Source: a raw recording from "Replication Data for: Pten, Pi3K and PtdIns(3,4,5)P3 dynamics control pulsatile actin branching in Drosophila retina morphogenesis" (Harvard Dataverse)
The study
The authors film living Drosophila retinas (pupal, inferred; exact age not recorded) and compare wild-type eyes with eyes in which Pten, Pi3K or Rac is altered, using reporters of junctions, F-actin, myosin II, PIP3 and related proteins. Pi3K makes the membrane lipid PIP3 and Pten removes it. Each ommatidium has four cone cells inside two primary pigment cells, surrounded by lattice cells and bristles.

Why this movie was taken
It is one of several recordings of myosin II in pten3 mutant eyes (EGUF method), for comparison with wild type. Grey is Sqh::GFP, the myosin II regulatory light chain. Single panel, face-on confocal view, 60 frames 59.4 s apart, 0 to 58.4 min; time 0 is the first deposited frame (frame 19 of the acquisition). Original scale 0.124 µm per pixel, since downscaled. No stimulus is recorded. Stacks were z-aligned, smoothed and projected, so depth is lost; black margins are probably drift-correction padding. The eye is curved and the slab thin, so dark edges, changes in visible area or fading may be focus drift or bleaching. Brightness cannot be compared between movies.

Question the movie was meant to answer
How is myosin II distributed among the cells and contacts of a pten3 mutant retina, and does its distribution or the cells' shape change over about an hour?

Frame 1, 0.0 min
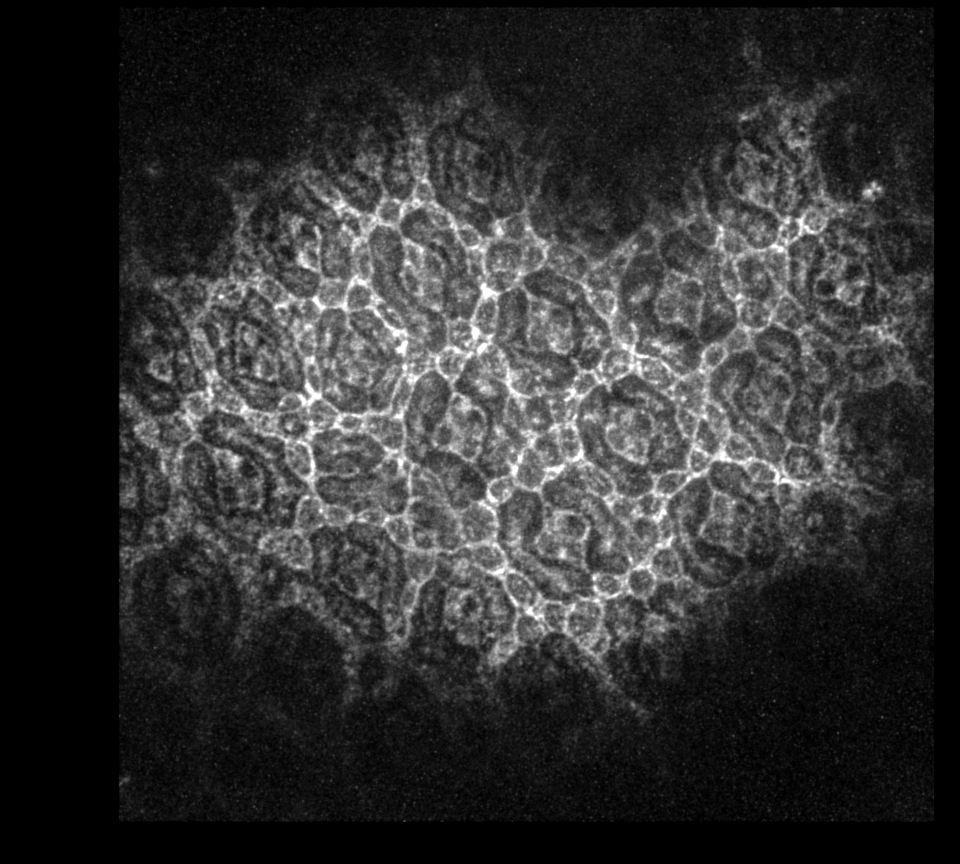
The pupal retina is an epithelium of repeating ommatidia, in which four cone cells sit inside two primary pigment cells, and lattice cells and bristles share the borders between units. Adherens junctions hold these cells together, and myosin II pulls on actin to shorten contacts and tense the apical surface. In the wild-type eye, other work shows lattice contacts repeatedly shrinking and lengthening as actomyosin contraction alternates with protrusive, branched-actin assembly. Without Pten, PIP3 should accumulate, which could shift that balance, probably through Rac and actin. Sqh::GFP shows where myosin II is, not how much tension it generates.

At this moment myosin II is concentrated in the lattice, lining the small cells and thickening at many vertices and some short contacts. Cone-cell clusters carry moderate, patchy myosin, while much of the surrounding primary pigment cells' apical area is poorer in it, with faint mesh-like texture. The packing looks irregular: ommatidia differ in size and outline, and lattice cells range from narrow to rounded, sometimes grouped rather than in single file. That fits a disturbed lattice, though young age or oblique optical sectioning could contribute. Whether the bright contacts are stable cables or passing pulses needs later frames; the dim periphery probably lies outside the slab.

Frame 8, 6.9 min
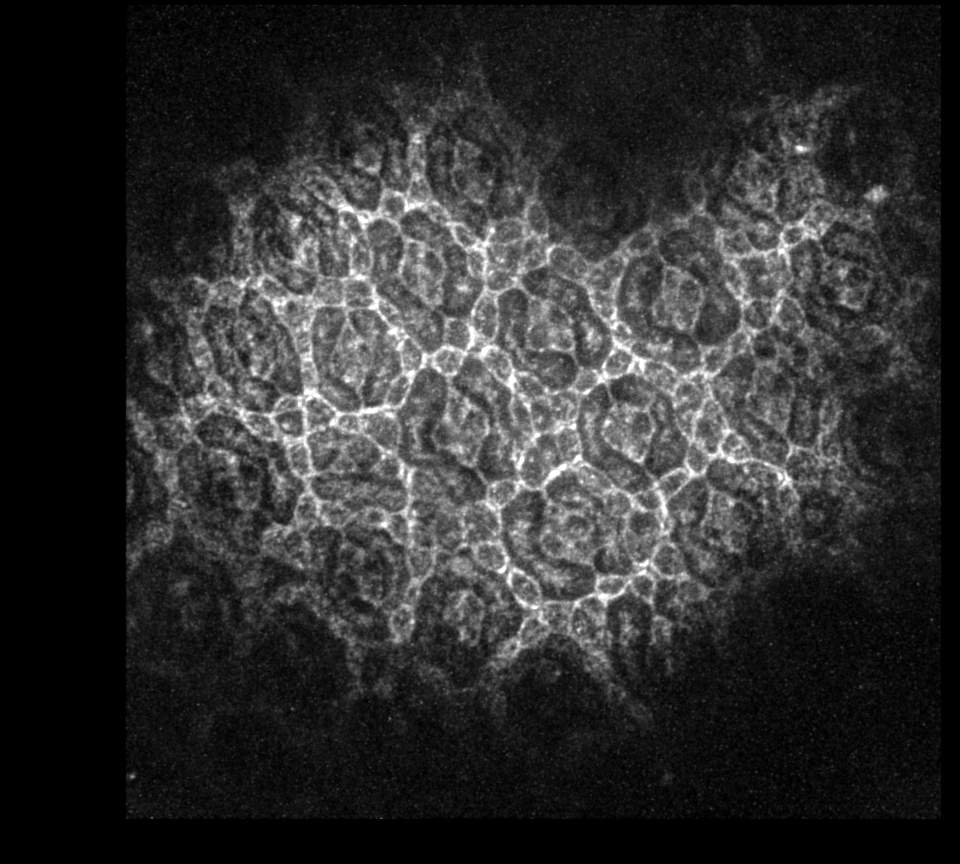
Lattice cells are redistributing myosin II within minutes, so the bright contacts seen at the start are not all stable cables. In the left half of the tissue, a chain of small, partly rounded lattice cells separates two neighbouring units. From about 2 min, the border between this chain and the primary pigment cell on one side gathers myosin, rising by about a tenth relative to the surrounding tissue. By 6.9 min it is an almost continuous myosin-rich line. The small oval lattice cell beside it looks thinner and fainter around 6 min but never closes, so this is one contact being loaded and not a chain collapsing. Along another edge, myosin gathers into a straight, bright contact at 4 to 6 min, then becomes less uniform.

Actomyosin tension probably builds along these contacts one at a time, straightening them without clearly shortening them. Nearby lattice cells stay rounded and the overall arrangement of ommatidia persists, so the change is local.

Cone cells and primary pigment cells also show shifting internal myosin texture, though small focus changes could expose different apical levels. One interval cannot show whether these contacts will unload again.

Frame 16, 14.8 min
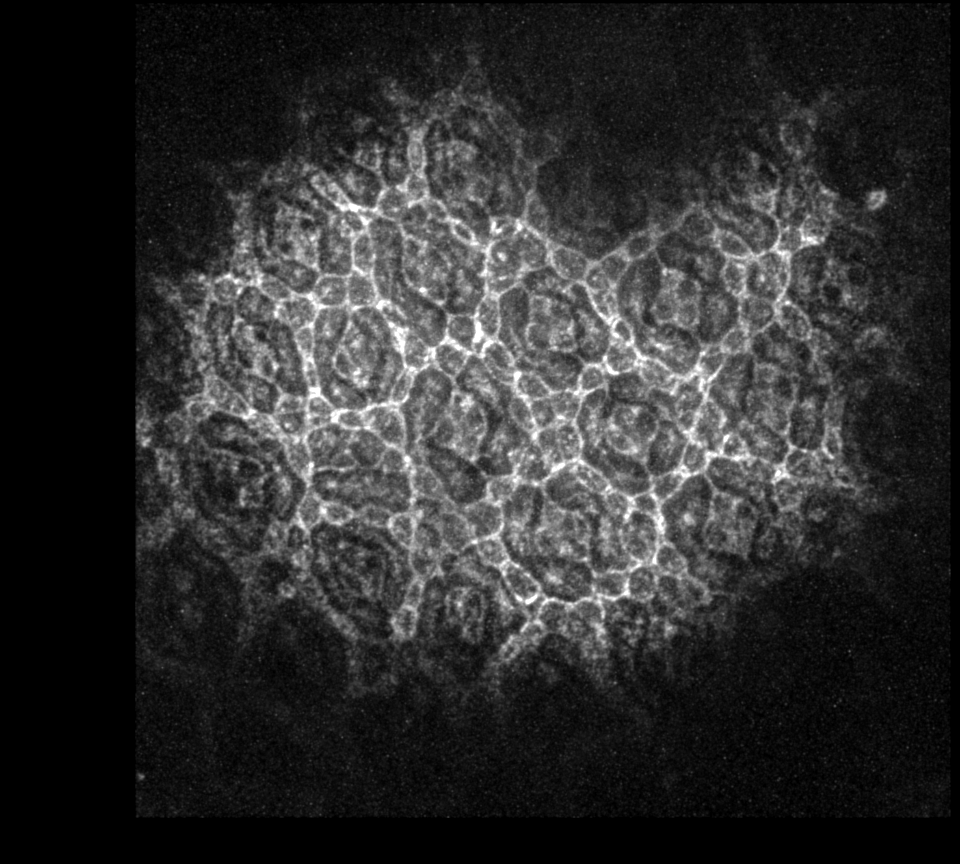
Contacts are gaining and losing myosin independently while most lattice cells keep their size. In the left-hand chain, the border with the primary pigment cell keeps its myosin-rich line, only slightly weaker at 14.8 min than at 13 to 14 min. The small oval lattice cell beside it is hard to outline at about 8 to 11 min and is clear again by 13 to 15 min, still lined by myosin. It does not reopen from a collapsed state; its thin borders probably regain myosin, or come back into the optical slab.

Near the centre, myosin thickens along an edge between two ommatidia around 11 min, then thins. From about 13 min the contacts between the lattice cells beside that edge fade, so that by 14.8 min neighbouring cells read as one broad profile. Loss of myosin from these shared contacts would lower the tension there, although a contact dipping below the slab would look similar. Such asynchronous changes suggest that pten3 cells can still both load and unload their contacts. Ommatidia keep their neighbours.

Some primary pigment cells lose their dark apical crescents, revealing finer myosin mesh, but a slight shift in optical level could produce this without myosin recruitment.

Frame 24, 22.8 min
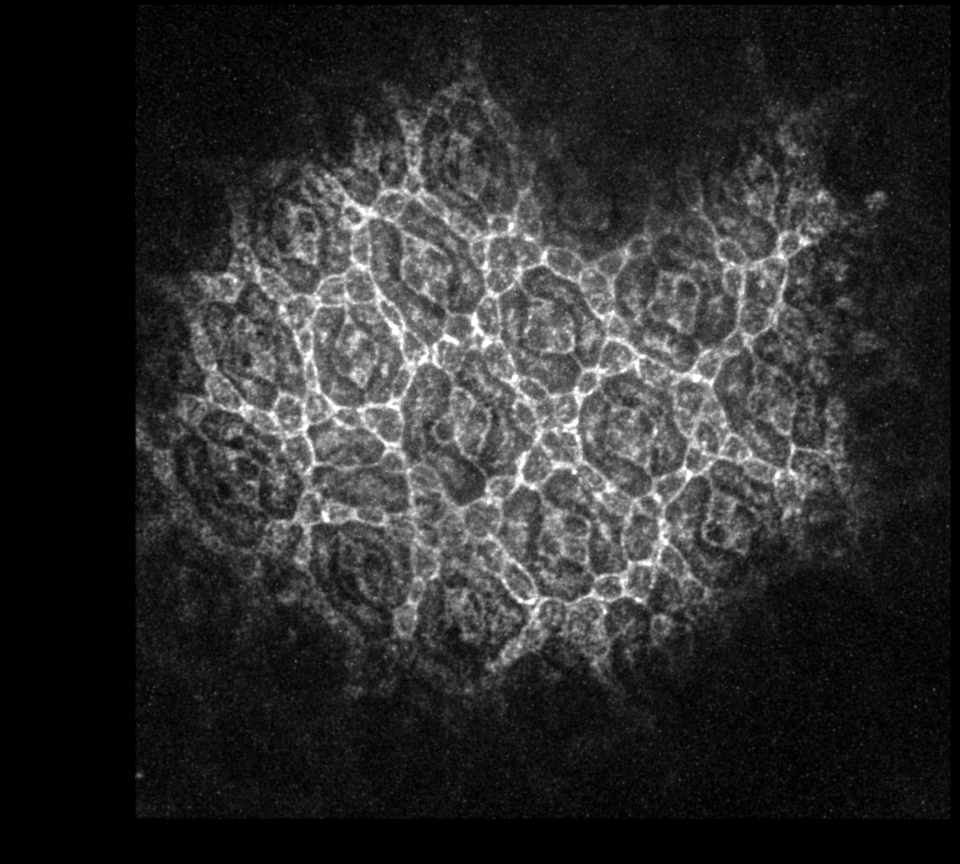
The lattice keeps cycling, and individual edges can load with myosin more than once without the cells beside them collapsing. In the left-hand chain, the line along the primary pigment cell border strengthens again near 17 to 18 min and weakens by about 22 min, while the small oval lattice cell beside it stays open throughout. The pulse is therefore in the contact's myosin more than in the cell's area.

Below the central ommatidium's left side, a straight myosin line persists to about 20 min, then weakens within about a minute. Between the two upper ommatidia right of centre, myosin lines a long edge at about 18 to 20 min. Beside the central line, a broad, speckled profile is divided from about 20 min by a reappearing myosin-lined contact. It was thus at least two lattice cells whose shared contact had been myosin-poor or below the slab, and not one cell constricting apically.

Neighbouring contacts therefore remain out of phase, and the ommatidial arrangement holds. Most primary pigment cells still carry little myosin apically.

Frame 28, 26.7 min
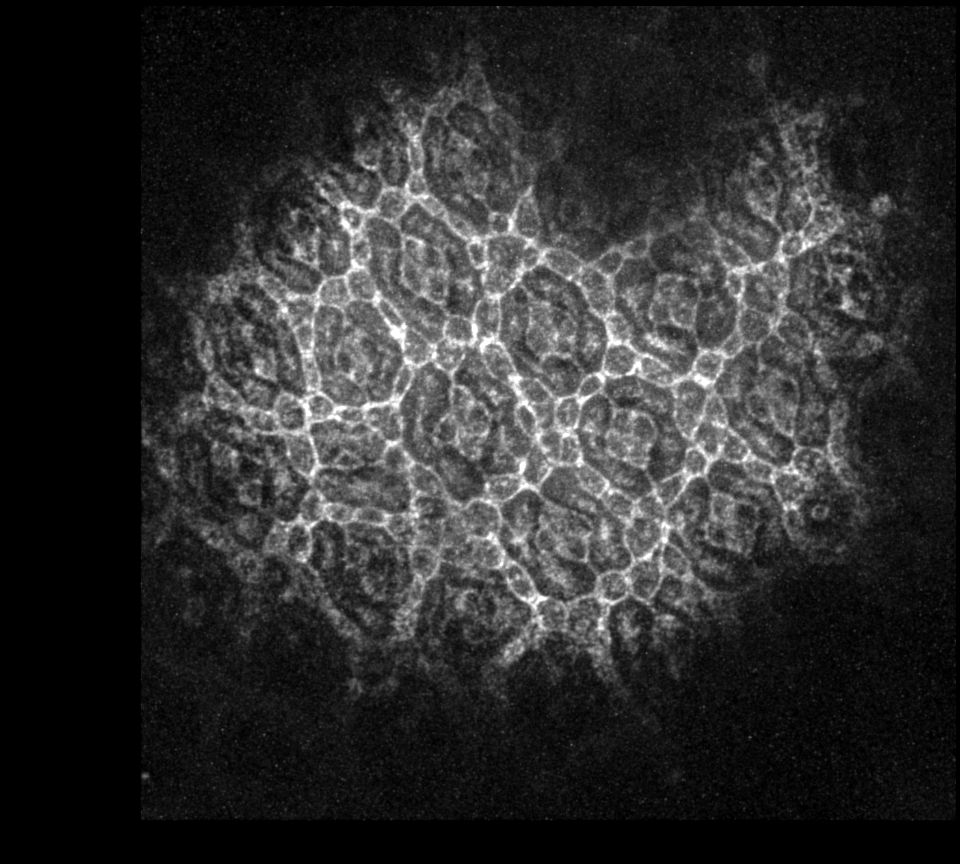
The lattice keeps pulsing edge by edge. Along the border between the upper-right ommatidium and the one below it, myosin starts as an almost continuous line beside a pointed lattice cell. From about 24 min that cell rounds up. The oblong lattice cell next to it stays open, and myosin remains dense at the vertex at the border's far end. Tension along the border has probably eased, or protrusion has begun to win, while the vertex stays contractile.

In the left half of the tissue, the lattice chain's border with its primary pigment cell does the reverse, gathering myosin again from about 24 min into a bright line that lasts to 26.7 min. The small oval cell beside it remains open. Below the central-left ommatidium, a short contact between a lattice cell and a primary pigment cell also becomes myosin-dense.

Within the upper-right ommatidium, a streak of myosin inside the primary pigment cell region strengthens slightly at about 26 to 27 min. A similar streak was visible earlier, so this is a weak, recurring signal, possibly a medial-apical pool or a small focus change. The ommatidia newly visible at the right margin more likely reflect a tilt or focus shift than myosin recruitment.

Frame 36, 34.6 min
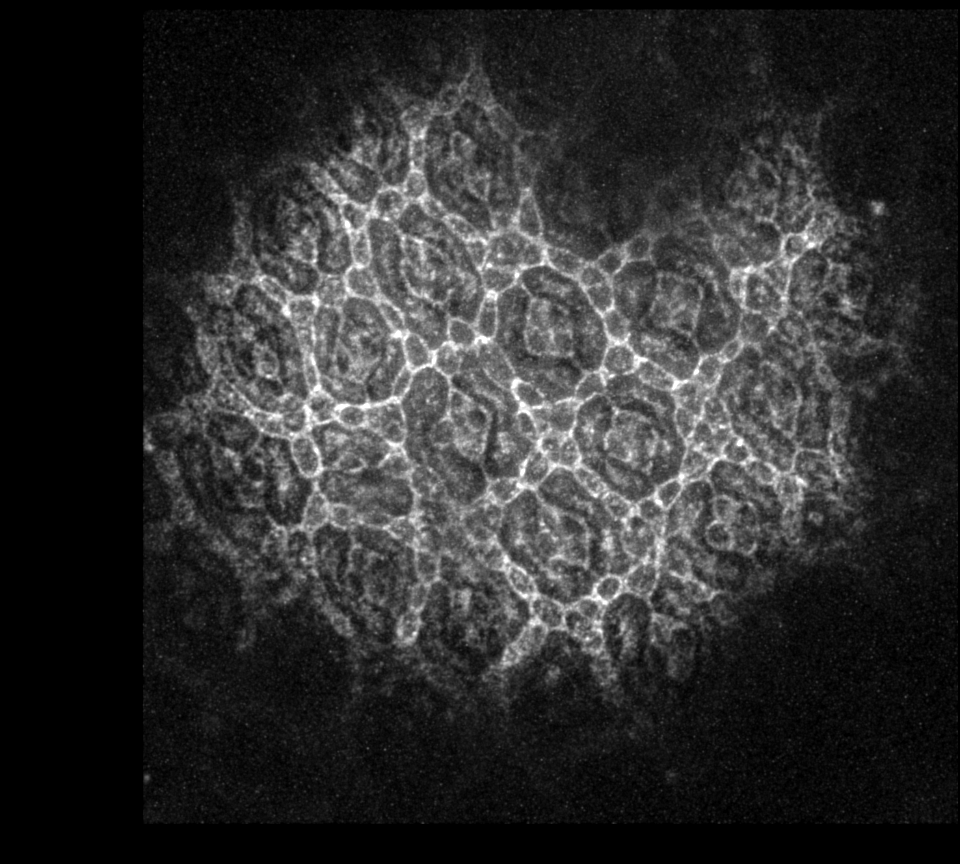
Some contacts load with myosin while others unload, and heavy loading does not always shrink the adjoining cell. Along the left-hand chain, the border with the primary pigment cell weakens slightly to about 30 min, then strengthens to its most myosin-rich state at 33.7 min. Over the same minutes the small oval lattice cell beside it widens, gaining roughly a quarter in apical area by 34.6 min. Tension carried along the border is therefore not simply squeezing this cell shut.

Below the central-left ommatidium, a short contact stays myosin-dense through 34.6 min, strongest near 31 min, so some contacts hold their myosin for ten minutes or more. Above the same ommatidium, the dense vertex loses much of its myosin from about 31 min. The elongated lattice cell beneath it broadens as myosin on its border with the primary pigment cell fades, probably because tension falls or protrusion wins there. The vertex has partly recovered by 34.6 min.

The myosin streak in the upper-right ommatidium's primary pigment cell region is weak again. Cone-cell outlines look crisper in two ommatidia from about 31 min, but a focus shift could explain that. Ommatidia keep their arrangement.

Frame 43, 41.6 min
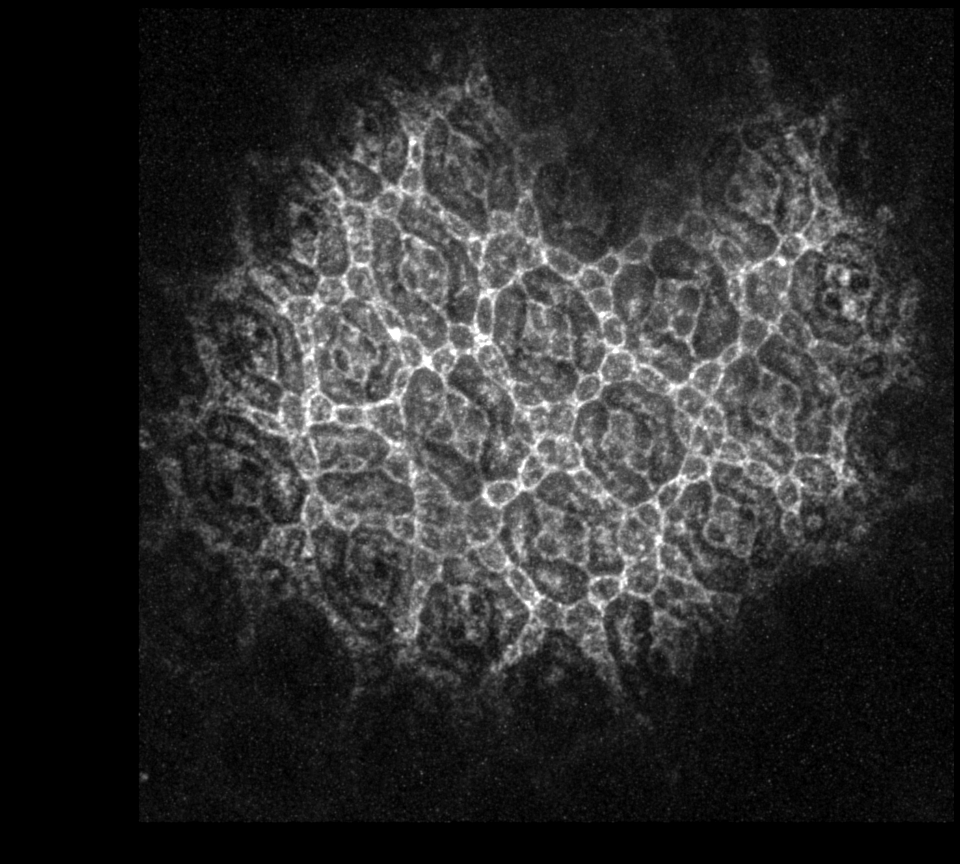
Lattice contacts keep loading and unloading out of phase, and by 41.6 min several cells near the centre stand open. In the left-hand chain, the line along the primary pigment cell border is strong at 35.6 min, then weakens to about 40 min. The oval cell beside it stays broad throughout, near its largest size. Above the central-left ommatidium, the vertex reaches its weakest at about 39 min and is rebuilding myosin by 41.6 min. Between the upper-right ommatidium and the one below it, myosin stays dense at a vertex until about 40.6 min, while neighbouring lattice cells round up and widen. By 41.6 min that vertex is less dense, so contractile activity there has probably eased.

Below the central-left ommatidium, one lattice cell becomes a clearer, rounder oval with a continuous myosin border, so widening does not require myosin loss. The short contact next to it loses some myosin by 40.6 min but regains it a minute later.

Myosin in a cone-cell cluster at the right margin brightens from about 40 min, mainly in two of its cells, which were also bright at the start. A shift in optical level could explain it better than recruitment. Ommatidia keep their neighbours.

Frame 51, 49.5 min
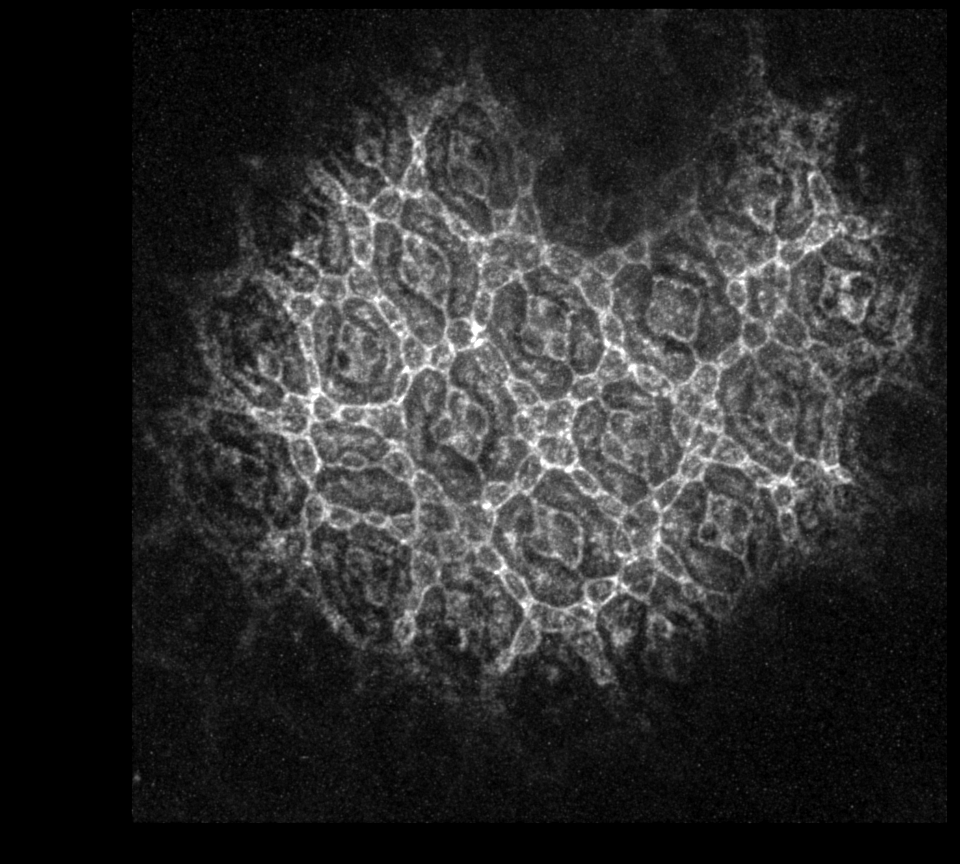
Myosin shifts between contacts again: a long-loaded edge unloads while a nearby vertex builds up. Below the central-left ommatidium, the short contact that had been myosin-dense loses its myosin between about 44 and 47 min. The lattice cell it bordered elongates into a larger oval, probably because tension on that side falls or protrusion wins. Its neighbour does the opposite: the open oval lattice cell holds its shape until about 44.5 min, then narrows, and by 47.5 to 49.5 min is a smaller profile beside a myosin-dense vertex, probably after apical contraction.

Above the same ommatidium, the vertex becomes denser than at any earlier time, and the tall oval lattice cell above it is narrower than at the start. Beside the left-hand ommatidium, a dense myosin contact disperses and an elongated lattice cell opens. Along the right flank of the lower central ommatidium, myosin strengthens into a line around 46.5 to 47.5 min, then weakens. In the lower-left chain, one small lattice cell is losing apical area.

Myosin outlines the cone-cell clusters more sharply in several ommatidia at once, which suggests a focus shift more than coordinated recruitment. Ommatidia keep their arrangement.

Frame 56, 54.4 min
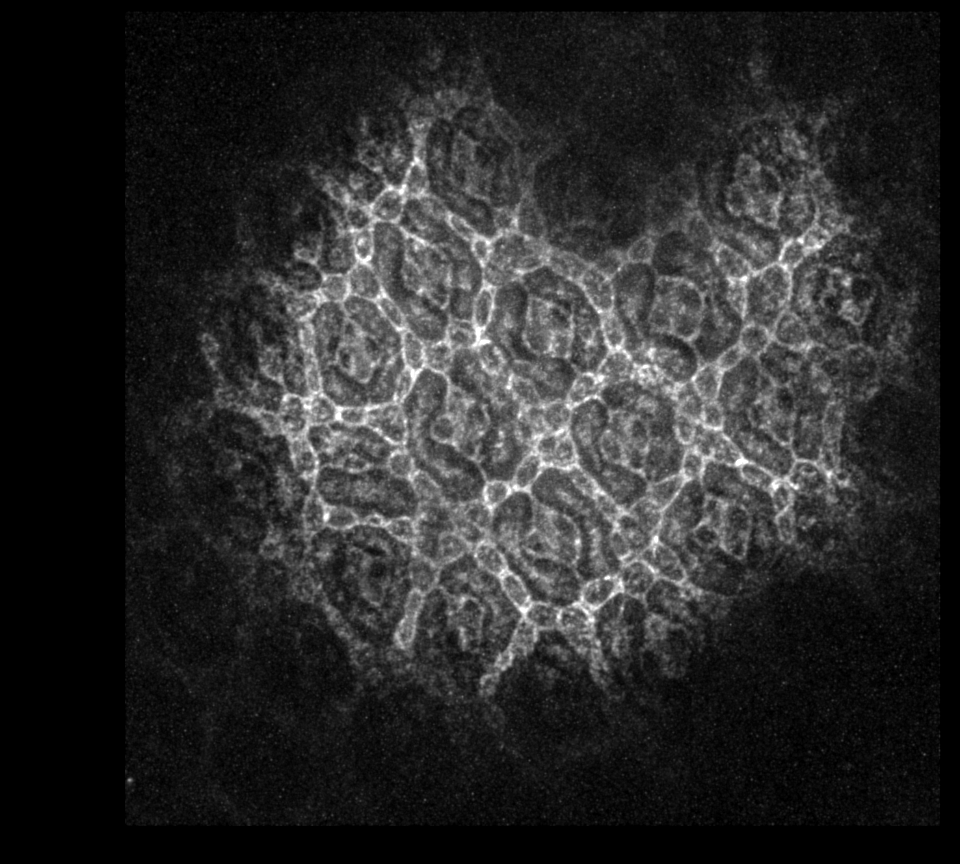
Some contractile sites hold while new myosin foci form elsewhere, so the pten3 lattice is still pulsing out of phase. Below the central-left ommatidium, the lattice cell that had narrowed beside a dense vertex rounds up. By 52.5 min it is a small ring, and by 54.4 min a rounded, myosin-lined profile, while the short contact nearby regains some myosin. Above the same ommatidium, the vertex stays myosin-rich to 54.4 min, changing shape but not clearly losing density, and the lattice cell above it remains a narrow oval. This is a slow contractile site compared with the edges around it.

At lower left, a short contact at one end of a lattice chain becomes dense from about 50.5 min and stays so to 54.4 min. Further along the chain, one small lattice cell keeps shrinking, to roughly half its area at 49.5 min, while its larger neighbour stays open. Local apical constriction probably drives this, though focus is drifting there. Between the upper-right and lower central ommatidia, myosin forms a broad, speckled patch at 53.5 to 54.4 min, possibly a medial-apical pool spanning more than one cell.

Darker primary pigment cell crescents in several ommatidia suggest a focus shift. Ommatidia keep their neighbours.

